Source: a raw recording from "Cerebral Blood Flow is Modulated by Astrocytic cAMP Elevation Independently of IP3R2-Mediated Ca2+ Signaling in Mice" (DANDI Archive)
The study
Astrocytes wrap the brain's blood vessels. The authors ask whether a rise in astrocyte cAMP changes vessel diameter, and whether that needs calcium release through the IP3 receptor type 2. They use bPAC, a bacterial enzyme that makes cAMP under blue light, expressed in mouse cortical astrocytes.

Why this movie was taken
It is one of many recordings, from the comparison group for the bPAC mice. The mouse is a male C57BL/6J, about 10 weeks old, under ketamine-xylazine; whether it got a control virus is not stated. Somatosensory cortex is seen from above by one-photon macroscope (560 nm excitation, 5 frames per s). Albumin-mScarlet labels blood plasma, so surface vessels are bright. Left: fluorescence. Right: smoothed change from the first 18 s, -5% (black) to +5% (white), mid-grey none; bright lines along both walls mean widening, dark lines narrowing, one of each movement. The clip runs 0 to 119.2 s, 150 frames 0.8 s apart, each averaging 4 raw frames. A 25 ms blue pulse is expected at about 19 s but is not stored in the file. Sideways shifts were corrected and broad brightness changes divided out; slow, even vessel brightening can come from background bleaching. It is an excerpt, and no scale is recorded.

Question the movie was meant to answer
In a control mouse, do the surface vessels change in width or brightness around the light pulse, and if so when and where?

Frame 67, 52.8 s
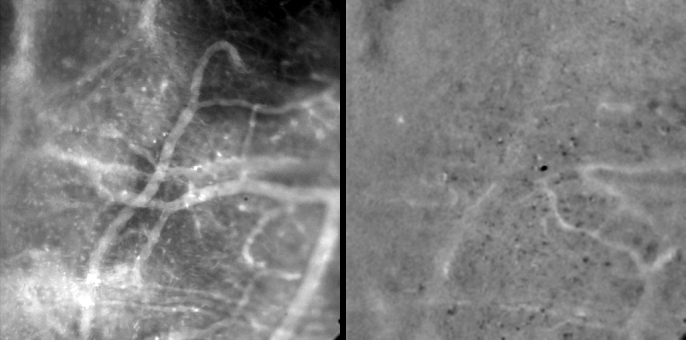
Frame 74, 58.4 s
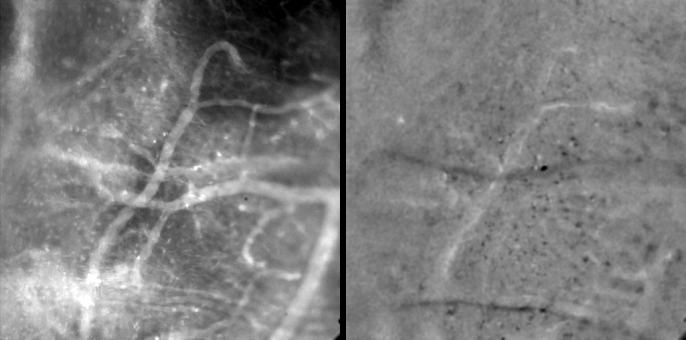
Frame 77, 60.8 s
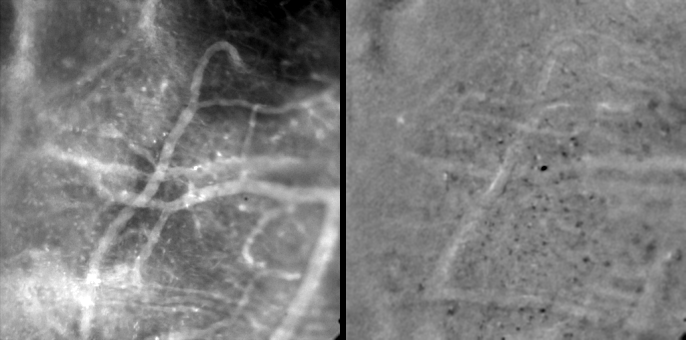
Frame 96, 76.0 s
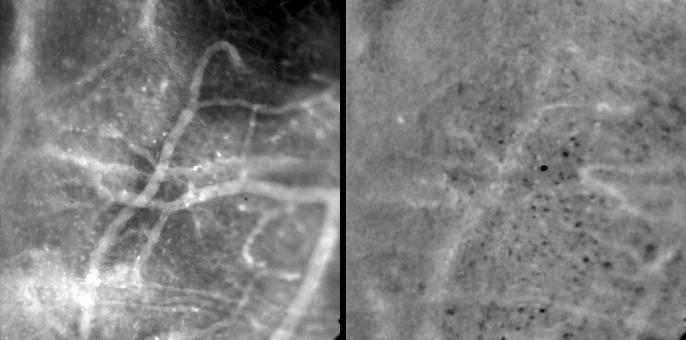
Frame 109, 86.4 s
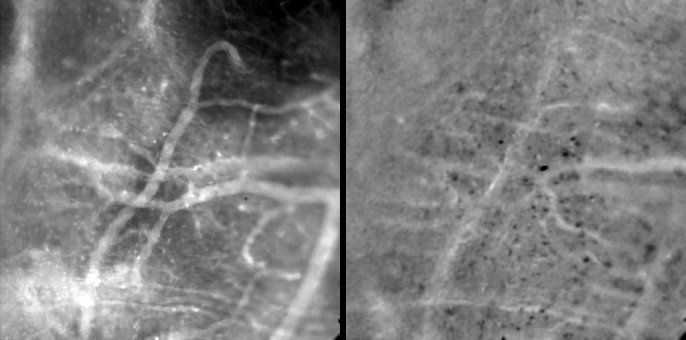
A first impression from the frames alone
A single bright point appears at the loop's tip and stays for over a minute. Frames: the point is not evident in the change map at 36.8-37.6 s. It is distinct by 40.8 s, remains while the loop around it returns to neutral (44.0, 52.8, 60.8-64.0 s), and is still faintly visible in many later frames. Nearly all other point changes in the bed are dark. The notes do not explain it. Inference: a dye-bearing cell may have lodged or crawled there, a short plasma pocket may be trapped beside a stalled red cell or leukocyte, or there may be a focal leak. A fixed punctum that shifted into focus is the dull alternative. Its appearance after the strong 33.6-35.2 s burst is suggestive, but this is a single event.

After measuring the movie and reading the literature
A dark body leaves as a point brightens
In one of six movies, a small point among the mouse brain's surface vessels brightens suddenly and stays bright just as a small dark body moves away from it into the neighbouring vessel, which probably means a blood cell that had been held there let go.

Several decisive tests cannot be run here: there is no cell label, no scale, no faster data and no second recording of this spot. One test that could be run came out against the simple reading: before it brightened, the point was not a dark hole but already slightly brighter than the strand on either side. What follows concerns one event in one of six movies.

The first reader saw a real thing. Beside the loop of thin vessels, a point 5-6 pixels across brightens by 1.5% within about two frames at 40-41 s and stays bright to the end of the clip. Random tissue never steps by more than 0.3%. A weaker rise comes earlier.

What the stills hid is a partner. As the point brightens, a compact dark body appears on its loop-facing side, slides to the loop over frames 52-58, and is gone by frame 59. Of 99 testable bright steps in six movies, this is the only one with a moving dark neighbour; the same test succeeds at 9 of 18,000 random places and times, with outward travel at 2. The test was designed after seeing the case.

The best reading is unmasking. Plasma carries the dye and blood cells look dark. A cell or small clump seems to have been held beside the loop, let go, and drifted into it, while plasma filled its place. Gain and deficit are similar in size for three frames, less so in the fourth. A leukocyte is plausible because rolling leukocytes stay in view for seconds, but identity, and whether flow was blocked, are untested. The deficit before release also varied, weakening and deepening around the loop's burst, which a single still cell does not explain.

Rivals remain. A plasma pocket trapped by a stall fits the onset. A bright cell lodging fits the already bright patch but not the departing dark body. A fixed speck slipping in focus should leave a dark pole that stays.

Processing is an unlikely source: the left panel shows both bodies, frame shift is 0.02-0.04 pixels, and averaging four frames cannot create a travelling spot. It does hide the first step of the move. The change map's early reference makes a vacated place look like an arrival, and the excerpt may have cut off the cell's arrival.

The paper could not be found to read; the record is silent. The nearest opened work shows held dark shadows released when flow resumes. What is left is one probable release seen with simple optics, of unknown cause.

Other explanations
1. Trapped plasma pocket beside a stalled dark cell, or a stall upstream. Fits the bright and dark pair at onset and the already bright patch; but the dark body leaves within 6 s while the point stays bright for more than a minute, and frame-to-frame fluctuation is unchanged (0.159 before, 0.153 after). About 0.15.
2. Dye-bearing cell lodging (first reader's lead idea). Fits the already bright patch getting brighter; no bright object is seen arriving, and the departing dark body is unexplained. About 0.08.
3. Shift or focus change of a fixed punctum. The dark partner named by the first reader as refutation exists, but it travels and vanishes while the bright pole stays, and image shift is 0.02-0.04 px. Fixed flickering pairs in rec_16129976 look different. A local focus change, which could explain the slow earlier drift, is not excluded. About 0.07.
4. Chance meeting of an unrelated passing dark body and a bright step. A loose pair count in this movie is near chance (4 against 2.6); the stricter moving-body test is not. About 0.04.
5. Focal leak. Should spread or keep rising; the point stays compact and level. About 0.01.
Trigger by the expected pulse (about 21 s earlier) or the loop's 33-35 s burst (5-6 s earlier): one event, untested.

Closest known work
Nearest opened: PMC10495839 (passages). Capillary stalls in mouse cortex seen as stationary dark shadows in labelled plasma until flow resumes, most under 8 s. Same: a dark body held, then gone. Differs: two-photon, mostly red cells, flow shown to stop. Left as new: only that one probable release, with the slow exit, is seen by one-photon macroscope in an uninjured control mouse.
Others opened in part:
- PMC9128835: antibody-labelled leukocytes; rolling cells stay in view 2.3-20 s. Same: slow single cell. Differs: labelled, around a stroke.
- PMC8962364: leukocyte plugging linked to transient stalls; pericyte loss, OCT.
- PMC12340613: stalls can last minutes and repeat, with loss of oxygen.
- PMC9606131: the albumin-mScarlet plasma label; blood cells dark; also used on a macroscope.
Not opened (search abstracts only): PMC13334891, PMC13681361, PMC8754422.

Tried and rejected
- Ramp from time zero: rejected, abrupt step, though a smaller rise came first.
- Whole or local image shift: 0.02-0.04 px.
- Looking for a dark hole in the intensity image before the step: not found; the point was already a slight bright bump. Counts against unmasking.
- Steadiness of the deficit before release: not steady. Counts against one still cell.
- Fluctuation drop as a sign of stalled plasma: none.
- Loose field-wide bright/dark pairs: main 4 against 2.6 by chance; rec_16129990 4 against 1.1; rec_16129986 13 against 8.5; rec_16129977 2 against 1.4; rec_16129976 0 against 0.5; rec_16129980 0. Not specific: those viewed were mostly vessel width changes or stationary capillary patterns.
- Moving-dark-body test on all testable steps: 1 of 16 in the main movie, 0 of 37, 13, 8, 25 and 0 in the others.

